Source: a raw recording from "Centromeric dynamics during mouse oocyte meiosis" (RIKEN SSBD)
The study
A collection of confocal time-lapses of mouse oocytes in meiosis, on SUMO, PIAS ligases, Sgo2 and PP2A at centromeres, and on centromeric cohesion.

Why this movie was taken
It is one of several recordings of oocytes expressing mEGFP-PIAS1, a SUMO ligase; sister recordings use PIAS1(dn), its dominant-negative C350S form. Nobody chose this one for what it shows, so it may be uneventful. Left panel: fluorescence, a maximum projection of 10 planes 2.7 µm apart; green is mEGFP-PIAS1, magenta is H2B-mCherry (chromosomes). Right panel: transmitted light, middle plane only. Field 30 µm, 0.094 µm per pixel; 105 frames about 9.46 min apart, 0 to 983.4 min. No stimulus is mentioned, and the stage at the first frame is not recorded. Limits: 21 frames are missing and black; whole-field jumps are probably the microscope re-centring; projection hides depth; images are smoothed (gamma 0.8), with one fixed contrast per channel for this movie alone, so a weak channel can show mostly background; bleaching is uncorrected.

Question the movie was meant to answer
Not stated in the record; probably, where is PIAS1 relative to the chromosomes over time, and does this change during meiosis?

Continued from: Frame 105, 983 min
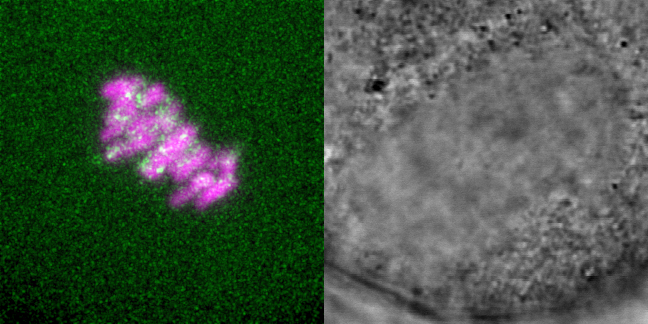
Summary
A mouse oocyte matures by condensing its recombined homologues into bivalents, separating these in meiosis I, then holding sister chromatids on a second spindle. This oocyte began with an intact germinal vesicle, which broke down between 28 and 38 min. By 76 min its chromatin had condensed into compact bivalents, and about 20 were later countable. For hours they swapped neighbours, formed transient files and gradually shared an orientation, without a lasting plate. Motors and changing kinetochore contacts probably drove this, but microtubules were unlabelled.

The bivalents formed a broad band at 539–558 min, still undivided at 567 min, and homologues had separated by 577 min, as expected when separase cuts arm cohesin. By 615 min the sets lay about 20 µm apart, with probable polar-body cytokinesis. No nucleus was seen re-forming in the available frames. The oocyte's chromosomes made a metaphase II plate by 700 min and kept it, with strays and tilting, until 983 min. No sisters parted, consistent with arrest.

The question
The movie answers partly: mEGFP-PIAS1 association with chromosomes changes during meiosis. At 0–19 min it was dim but confined to the nucleus; it fell by 28 min and was gone at 38 min. Cytoplasmic signal then rose steadily. No centromeric foci stood out from 76 to 473 min, but a faint diffuse excess lay over the bivalents, plain by about 454 min. Brighter specks appeared as homologues parted (577–596 min), and strong patches at chromosome ends and junctions by 671 min, while the polar-body set showed none. Patches had mostly faded by 738 min and multiplied again from about 900 min. Some sites suit pericentromeres; pole-facing tips do not. In the dominant-negative recording measured the same way, chromosomes stayed no brighter than the gaps, so bleed-through is an unlikely explanation. Accumulating protein may still explain part of the rise, and without a centromere marker exclusive centromeric binding remains unresolved.

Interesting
1. mEGFP-PIAS1 formed an arc about 6 µm wide on the midzone side of one chromosome set at 615 and 624 min. A similar arc lies between the sets in one sister recording, but none was seen around division in the two dominant-negative recordings viewed. PIAS1 may act on the central spindle or midbody; in worm oocytes the PIAS ligase GEI-17 moves to the spindle midzone (PMC5222697). Confidence is moderate for the structure, low for its identity; tubulin and Aurora B/C labelling with denser imaging would test it.

2. PIAS1 patches became strong after homologue separation, faded, then multiplied during metaphase II. Binding may depend on meiotic stage or respond to SUMO targets. The change is fairly certain, its cause not: expression, depth and bleaching contribute, and a sister oocyte still in meiosis I late in recording also gained foci at chromosome tips. Endogenously tagged PIAS1 with a centromere marker, compared with C350S, would help.

3. Bivalents reached anaphase I without a durable compact plate, and two round outer bivalents stayed apart through at least 473 min. Two of the other PIAS1 oocytes had still not divided when recording ended, whereas both dominant-negative oocytes viewed formed bands and divided. PIAS1 overexpression might slow congression, but numbers are tiny, doses unknown, and normal variation or a tilted plate could explain it. Confidence is low. Tracking kinetochores and microtubules in 3D, with uninjected and H2B-only controls, and counting metaphase II chromosomes would test this.

